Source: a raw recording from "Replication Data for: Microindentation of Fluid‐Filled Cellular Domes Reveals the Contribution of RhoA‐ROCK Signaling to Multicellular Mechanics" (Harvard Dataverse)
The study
Cultured cell monolayers form fluid-filled domes, places where the sheet lifts off the dish. The authors indent domes with a micro-tensiometer to study RhoA-ROCK signalling in multicellular mechanics. Cell type and species are not stated; a lab sheet suggests iPSC-derived choroid-plexus-like epithelium.

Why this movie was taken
It belongs to a permeability assay with 4 kDa dextran, in which nine fields were each recorded twice at '0hr' and twice at '2hr' of Rho activator (probably Rho Activator II; dose unknown), with no untreated time-matched control. This is field 8, third of its four recordings, begun 160 min after the first baseline began. Live top view, one confocal plane, 4x/0.2 NA, field 3.1 mm wide (3.04 µm per original pixel). Grey is 488 nm-excited fluorescence, inferred to be dextran; darker areas then hold less dye in the optical section. Cells are unlabelled, domes are not annotated, and the bright specks are unidentified. Seven frames, 86 s apart, 0 to 518 s. Dextran and drug addition times are not recorded; no stimulus is recorded during filming. Contrast is fixed within the movie, with the brightest specks clipped; brightness cannot be compared between movies.

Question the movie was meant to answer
Does the dextran distribution across the monolayer change during these minutes at nominal 2 h of Rho activator, and if so, where?

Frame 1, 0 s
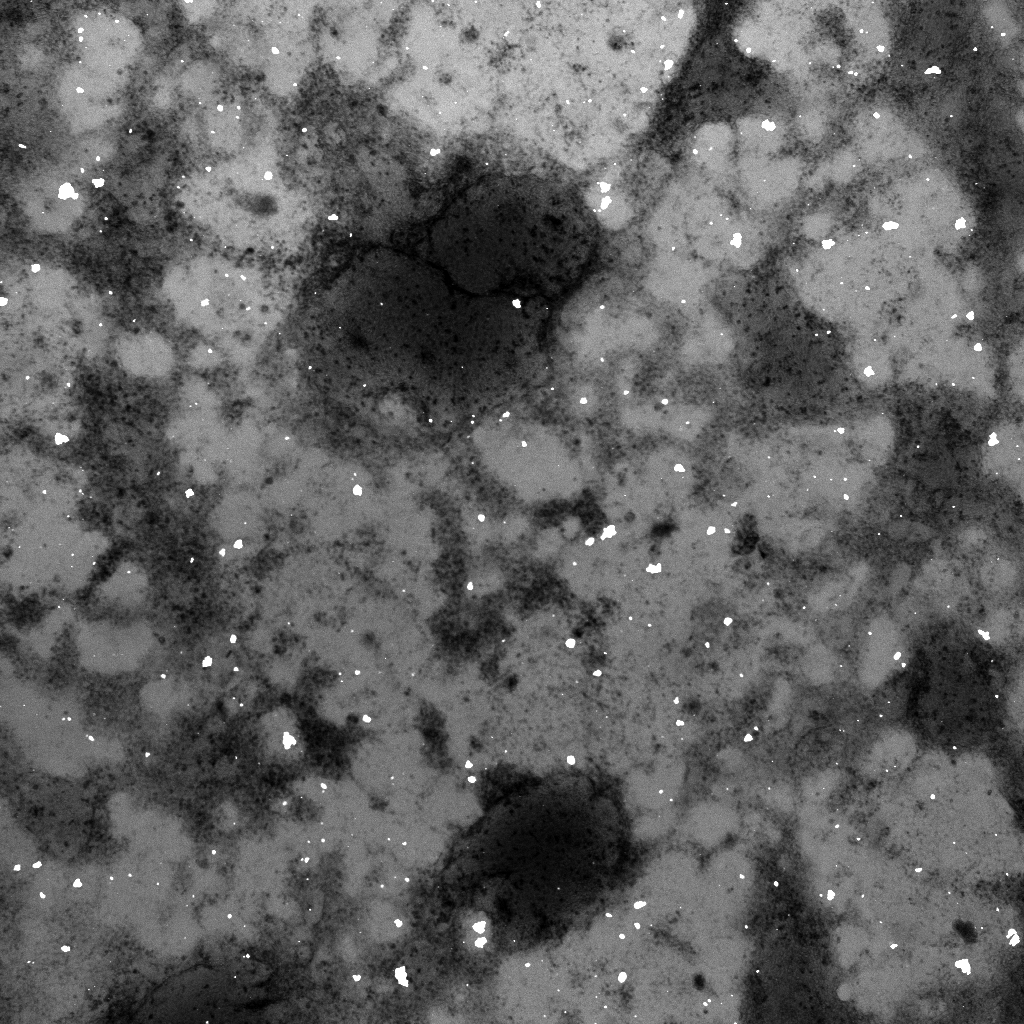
The system is an epithelial sheet that separates the medium above it from fluid trapped beneath. In other dome-forming epithelia, cells pump fluid toward their basal side and pressurise the space under the sheet until it lifts off the dish (PMC10690596), with tight junctions holding the fluid in. If these are choroid-plexus-like cells, how they do this is uncertain, because native choroid plexus carries its Na,K-ATPase apically (PMC7915972). A 4 kDa dextran is small enough to test the paracellular path between cells. Rho activator should act through ROCK and myosin II to raise contractility, which could pull junctions open, squeeze fluid out or stiffen the sheet, so the recording asks whether dextran redistributes at nominal 2 h of treatment.

Dextran is already very uneven across the sheet. It is scarcest in an adjoining pair of rounded compartments, roughly 0.5 and 0.7 mm across, and in another of about 0.5 mm nearer the opposite edge. Thin, still darker rims outline parts of them, as a curved cell wall crossing the optical section would. A fourth, cut off by the border of the field, shows a similar arc. These are probably domes still excluding dye, although tissue displacing dye could look similar. Cell-sized dark dots, typically 8 to 30 µm, speckle the compartments as well as the regions between them and probably mark dye-excluding cells. The smooth bright patches hold more dye, but one plane cannot tell whether it lies above or beneath the sheet. A single frame cannot show leakage.

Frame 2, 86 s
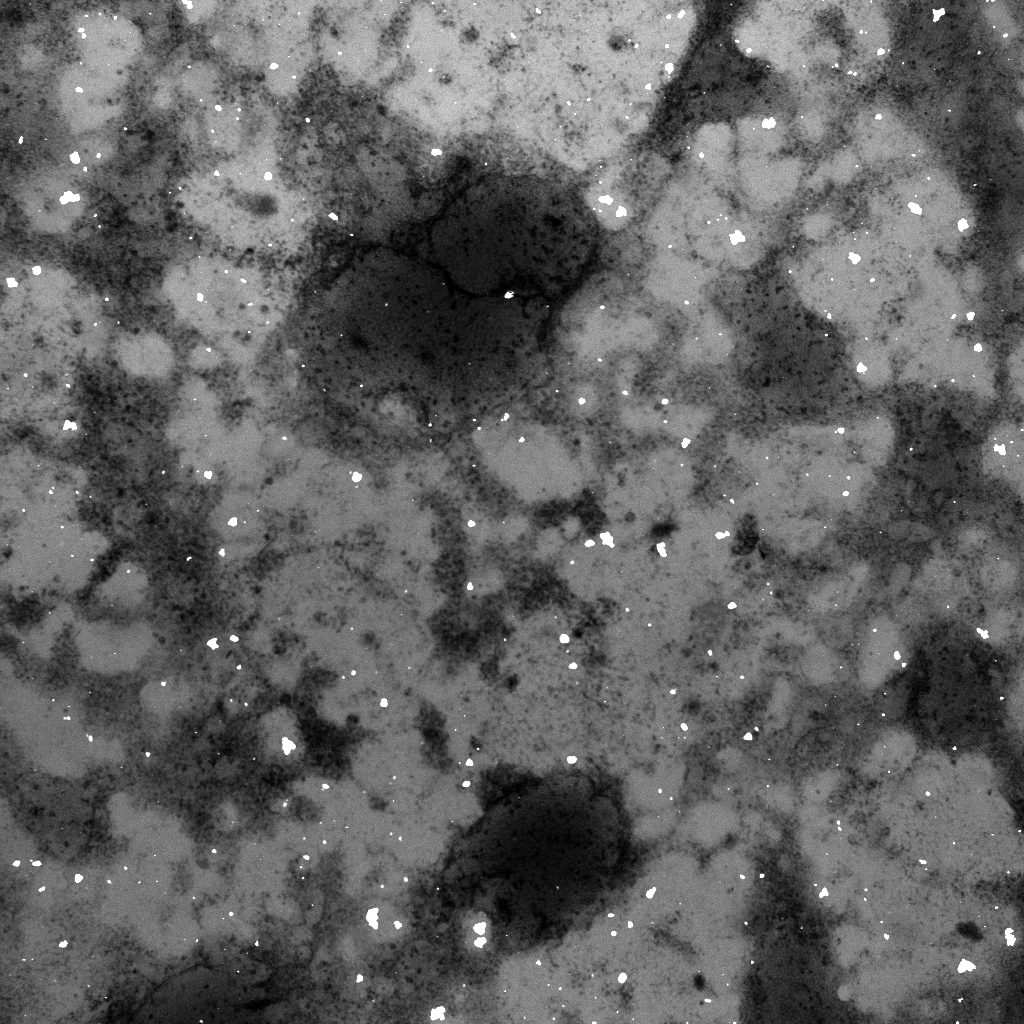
The sheet keeps its dextran pattern over these 86 s. The adjoining pair of probable domes and the one nearer the opposite edge stay as dye-poor as before, with no bright front entering from their margins. Their outlines and the thin wall between the pair stay in place, so neither collapse nor swelling is visible.

Free 4 kDa dextran should diffuse roughly 0.15 mm in this time, yet the boundaries stay sharp. Something must be limiting exchange, probably the cell layer and its tight junctions, though solid tissue displacing dye would look just as stable. A slow paracellular leak into so large a volume could also go unseen.

The dark, cell-sized dots keep their arrangement, as expected of cells held in a sheet. About half of the larger bright specks stay within 10 µm, while more than a quarter shift by over 30 µm in differing directions, a few by about 100 µm or more. The movers are probably loose aggregates in the fluid rather than migrating cells. One of them, lying beside the pair's shared wall within the larger compartment's outline, shifts about 35 µm until it lies over that wall, which does not move.

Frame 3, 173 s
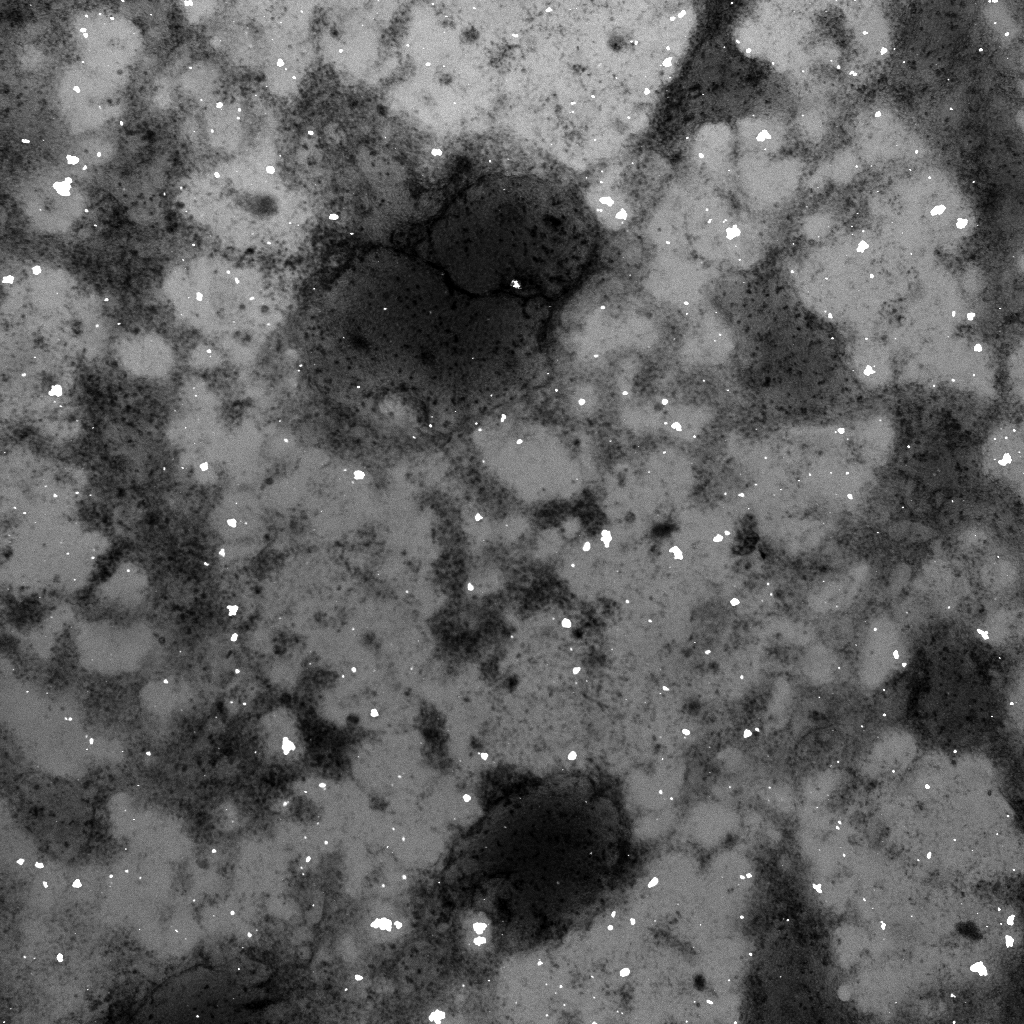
The sheet still holds its dextran pattern, now through about three minutes. The adjoining pair and the compartment nearer the opposite edge remain dye-poor to their centres, with no gradient advancing inward and no shift in their outlines or shared wall. Free 4 kDa dextran could by now have spread roughly 0.2 mm, close to the radius of the smaller compartments, so the persisting contrast strengthens the case for restricted exchange. Any contraction driven by Rho activator has produced no visible rupture or deflation in this interval, though slow leakage, or a steady state reached earlier, remains possible.

A bright speck lying over the pair's shared wall moves about 40 µm into the smaller compartment's outline while the wall stays put. It is probably a loose aggregate sliding over the sheet, not evidence of a breach, because one plane cannot show which side it is on. Nearly half of the other specks move less than 10 µm, including two beside the other dome, so those are probably stuck to cells, while a couple travel more than 100 µm.

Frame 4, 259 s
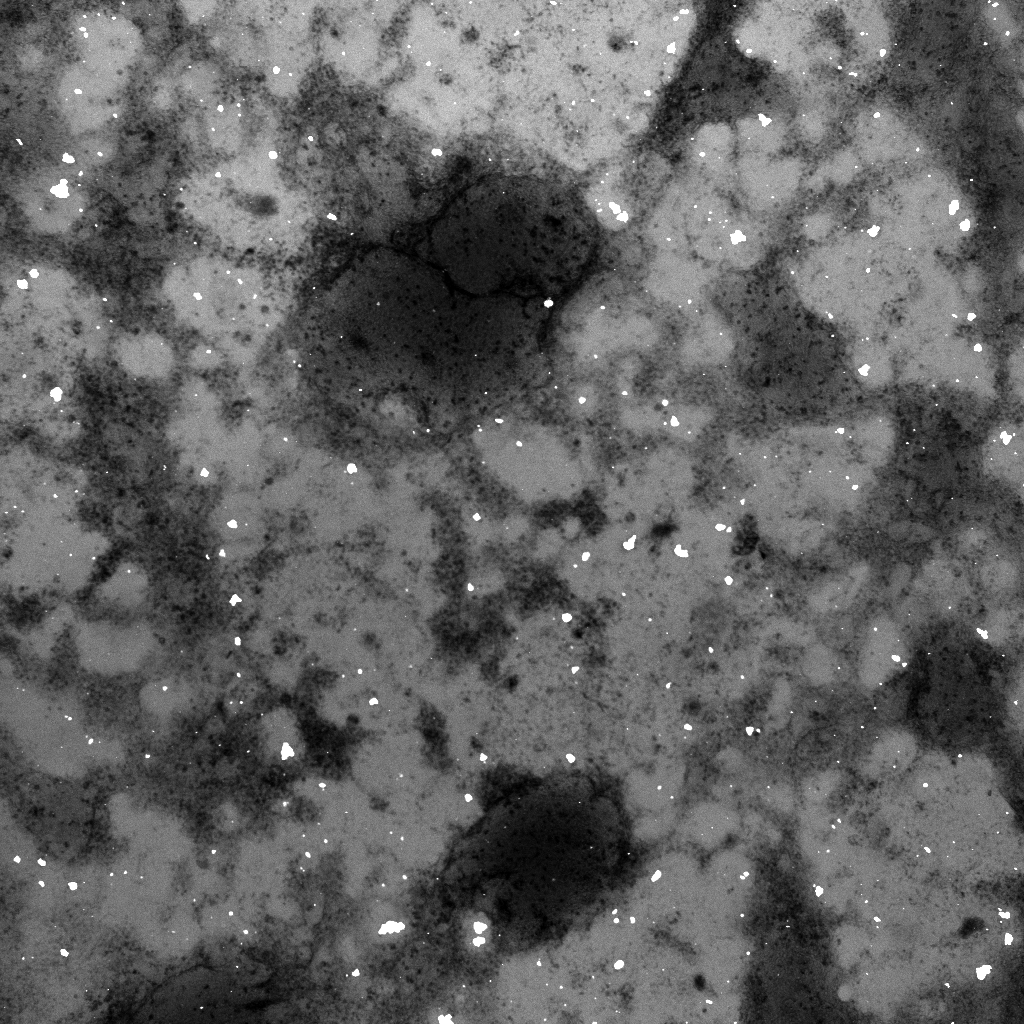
The sheet still holds its dextran in the same uneven pattern after more than four minutes. The adjoining pair and the dome-like compartment nearer the opposite edge stay dye-poor, with their margins and the pair's shared wall unmoved. Free 4 kDa dextran could by now have spread roughly 0.26 mm, about the radius of the smaller compartments, so open exchange should have blurred these boundaries.

The speck that had entered the smaller compartment's outline, if it is the same one, has now travelled about 110 µm to where the shared wall meets the outer margin. That is over 1 µm/s, far too fast for epithelial crawling and too far for Brownian motion of so large a particle. Fluid flow probably carries it, most likely above the sheet, since the dark wall neither stops it nor deforms. Far from the pair, a dye-excluding oval body turns by about 60° while moving only about 12 µm, so it is probably loose rather than part of the sheet. Other specks shift tens of micrometres in different directions, whereas the two beside the other dome remain fixed. Any contraction under Rho activator still shows no visible breach; a slow leak remains possible.

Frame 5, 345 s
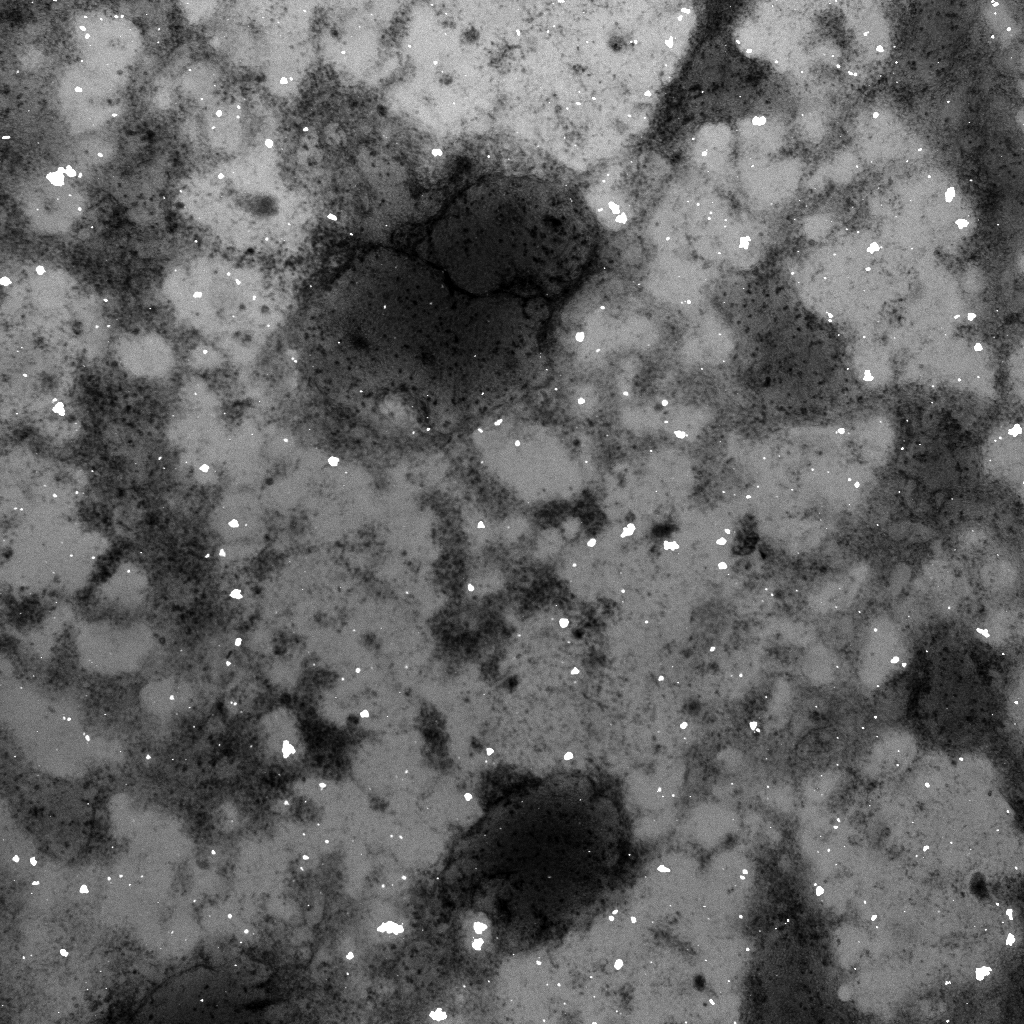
The sheet still keeps dextran unevenly distributed at nearly six minutes. Both members of the adjoining pair and the other probable dome stay dye-poor, with sharp, unmoved margins and no bright front entering. Any contractility driven by Rho activator is therefore not visibly opening or emptying them on this timescale, though slow leakage could escape notice.

The fluid is what moves. If it is the same one, the tracked speck has now left the pair's outline, travelling about 140 µm outward past the dark margin while the thin walls beneath hold their shape. That favours drift above the sheet, because an aggregate sealed inside a dome would need a breach to get out.

Far from the pair, the dye-excluding oval body, about 70 by 40 µm, shifts roughly 120 µm in a different direction and turns again. It is probably a detached cell clump carried by local currents, so not every dark spot belongs to the sheet. Elsewhere two bright aggregates that lay apart come into contact. The small dark dots around the oval body and elsewhere largely keep their arrangement.

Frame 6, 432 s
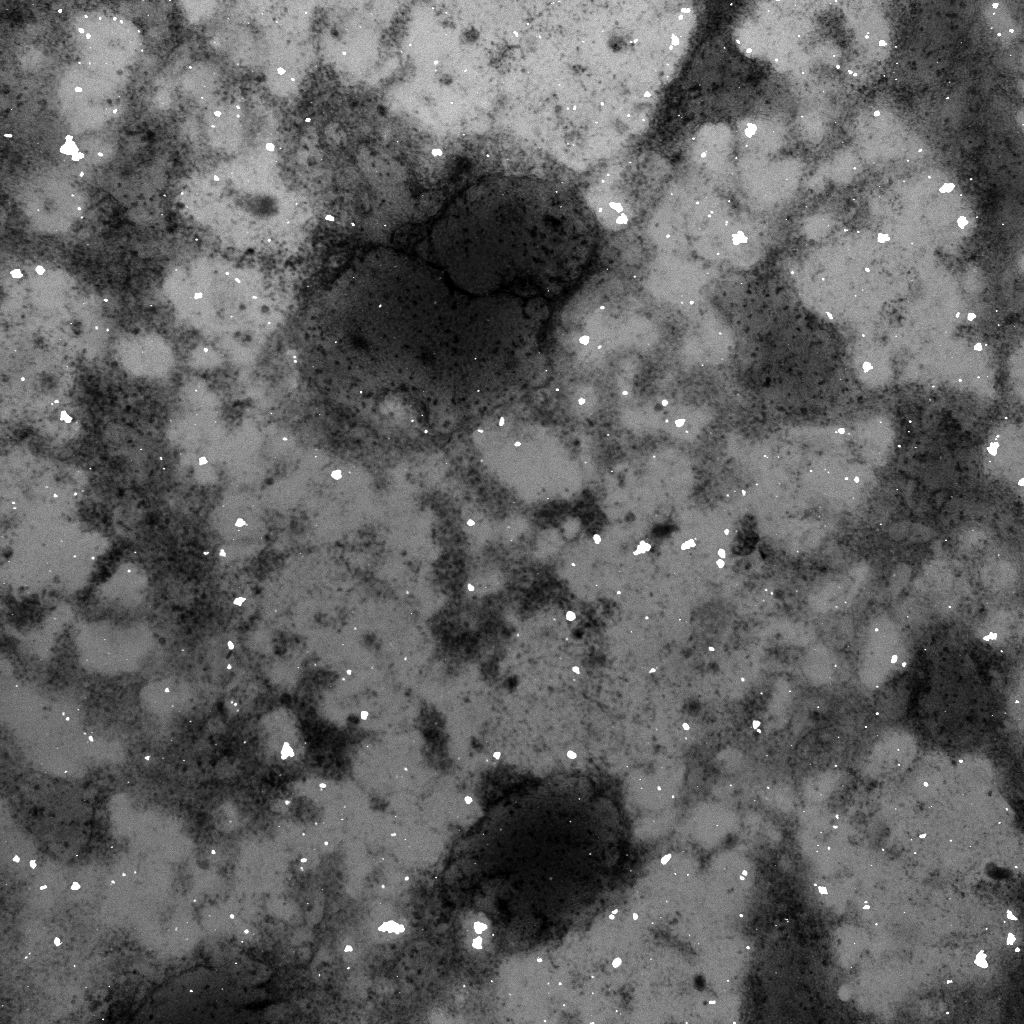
The sheet still keeps its dextran pattern beyond seven minutes, with no dye front entering the three probable domes and no movement of their walls. Free 4 kDa dextran could by now have spread roughly 0.34 mm, about the radius of even the largest dome. That dome stays darkest beside the shared wall, at about a quarter of the sheet's typical signal, and grades to about 70% toward its far side. A concentration gradient within one fluid pocket should have flattened noticeably by now, so the shading probably reflects how much dye-free volume the optical section crosses under a sloping roof, rather than dextran leaking inward.

Fluid motion continues. The detached oval body drifts about 75 µm further and turns by roughly 50°, as an unattached cell clump would. Elsewhere, one bright aggregate moves about 40 µm while its close neighbour stays put, suggesting the first is loose and the second stuck to the cells. Rho activator produces no visible breach here, though slow leakage remains possible.

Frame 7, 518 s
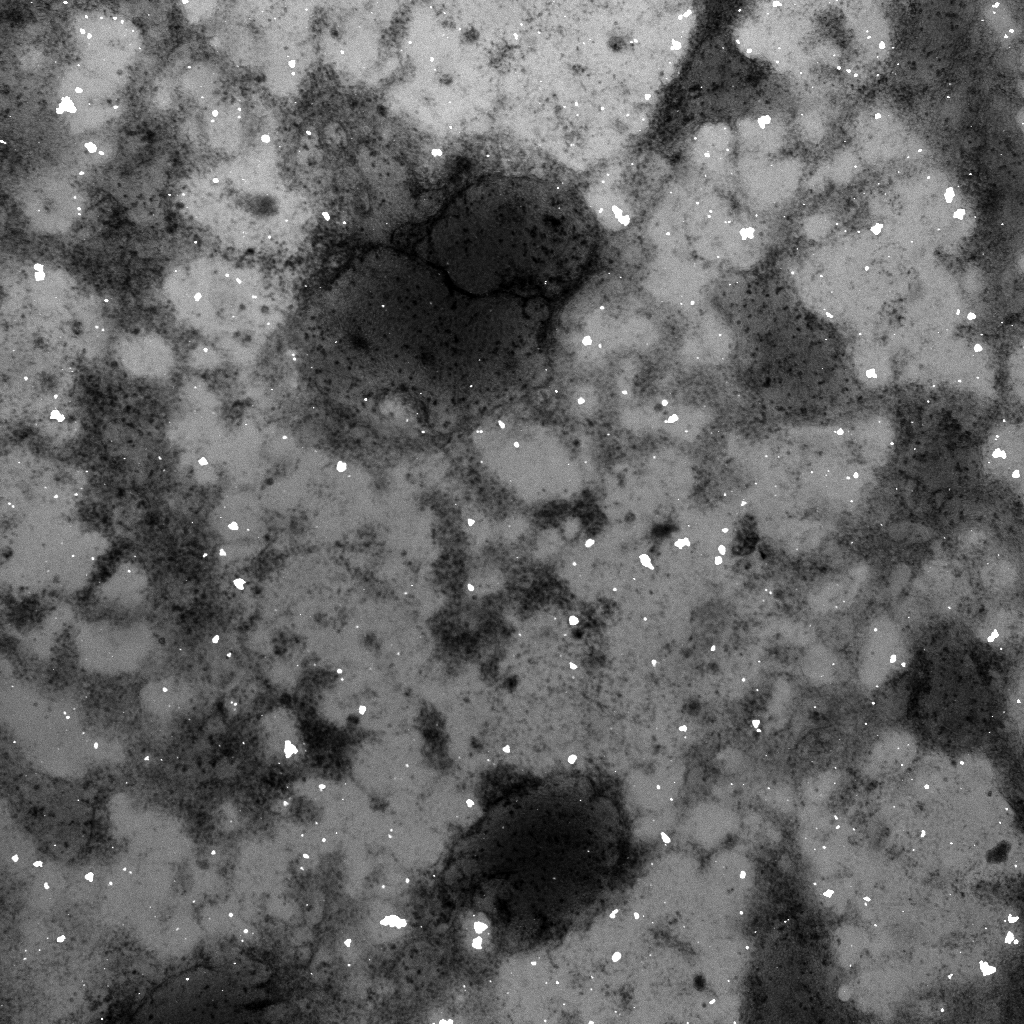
The sheet ends the recording with its dextran pattern essentially unchanged: the three probable domes stay dye-poor, their walls have not moved by more than about 2 µm, and no dye front has entered after 8.6 minutes. The whole field brightens slightly, but relative to it no dome gains more than about 1.5% of the sheet's typical signal. This argues against wide-open junctions or rupture. If a dome is about 100 µm tall and its epithelium has a permeability near 10⁻⁶ cm/s, about 5% of the outside dye would enter here, which should just have shown if dome fluid fills the optical section, so any leak is probably slower, or the dome taller. Without an untreated control, the stability cannot be credited to, or held against, Rho activator, and any earlier change would be missed.

The fluid still carries loose material. Near the border of the field, one bright aggregate appears to travel about 70 µm until it touches a neighbour that stays nearly put. Elsewhere, two aggregates that had been touching part again, the larger moving about 130 µm and the smaller about 50 µm, so contact need not mean sticking. The detached oval body drifts roughly 65 µm and turns again, while the small dark cell-sized dots of the sheet keep their places.

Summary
An epithelial sheet separates dextran-bearing medium from fluid beneath it. In other dome-forming epithelia, fluid pumped basally lifts the sheet (PMC10690596) and tight junctions retain it. Here, an adjoining pair of compartments and a third one are dye-poor at 0 s and are probably domes, as may be a fourth cut off by the field border, though solid tissue could also displace dye. All stay dye-poor to 518 s, with walls and margins in place and no dye front entering. Free 4 kDa dextran (about 135 µm²/s, PMC6722679) could spread roughly 0.37 mm in that time, so something restricts exchange, probably the cells and their junctions.

The fluid is less still. An aggregate beside the pair's shared wall, within the larger compartment's outline at 0 s, appears to lie over that wall by 86 s, cross into the smaller compartment's outline by 173 s, reach its margin by 259 s and be outside by 345 s. It then slows and has nearly come to rest by 518 s. A dye-excluding body, probably a detached cell clump, turns almost in place by 259 s, then drifts about 240 µm while turning further. The sheet's cell-sized dark dots largely keep their places.

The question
No, the dextran distribution does not detectably change, either in the three probable domes or in the sheet between them. The whole field brightens slightly from 0 to 518 s, but relative to it no dome gains more than about 1.5% of the sheet's typical signal, and the frames between show no transient front, collapse or swelling. Only loose aggregates and debris move.

The movie therefore answers clearly for large, fast redistribution, such as rupture or wide-open junctions, and partly for permeability: a leak adding about 5% of the outside dye should have been measurable if dome fluid fills the optical section, but a slower one would not. One plane cannot separate dye above the sheet from dye below it. Dye-poor, walled compartments also appear in another field before Rho activation, so the pattern alone is not a sign of the drug. Without an untreated time-matched control or the dye and drug addition times, the stability says nothing specific about Rho activator.

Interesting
1. Loose material moves intermittently and in differing directions. The oval body shifts little for 259 s, then drifts, and two aggregates touch and later part. Local currents are likely, but their source is a guess: convection or disturbance of the medium. Cilia are less likely if this is choroid-plexus-like epithelium, whose cilia are mostly non-motile apart from a transient perinatal phase (PMC4325912). Tracking beads at higher frame rate, with and without cells, and staining cilia would test this.

2. A dye-rich pocket about 100 µm across sits within the larger compartment's far margin, partly bounded by a dark arc, from 0 to 518 s. Its dye does not spread inward, so it is probably walled off, perhaps an infolding open to the medium or a small leaky blister. Confidence is moderate that it is separate and low on which. A z-stack with labelled membranes, plus bleaching of the pocket's dye, would distinguish them.

3. The paired compartments abut without merging, and small loops persist where their shared wall meets the margin. The wall may be an adhesion line or a fold of sheet. Confidence is low. ZO-1, actin and substrate-adhesion imaging, or puncturing one dome while watching its neighbour, would test it.

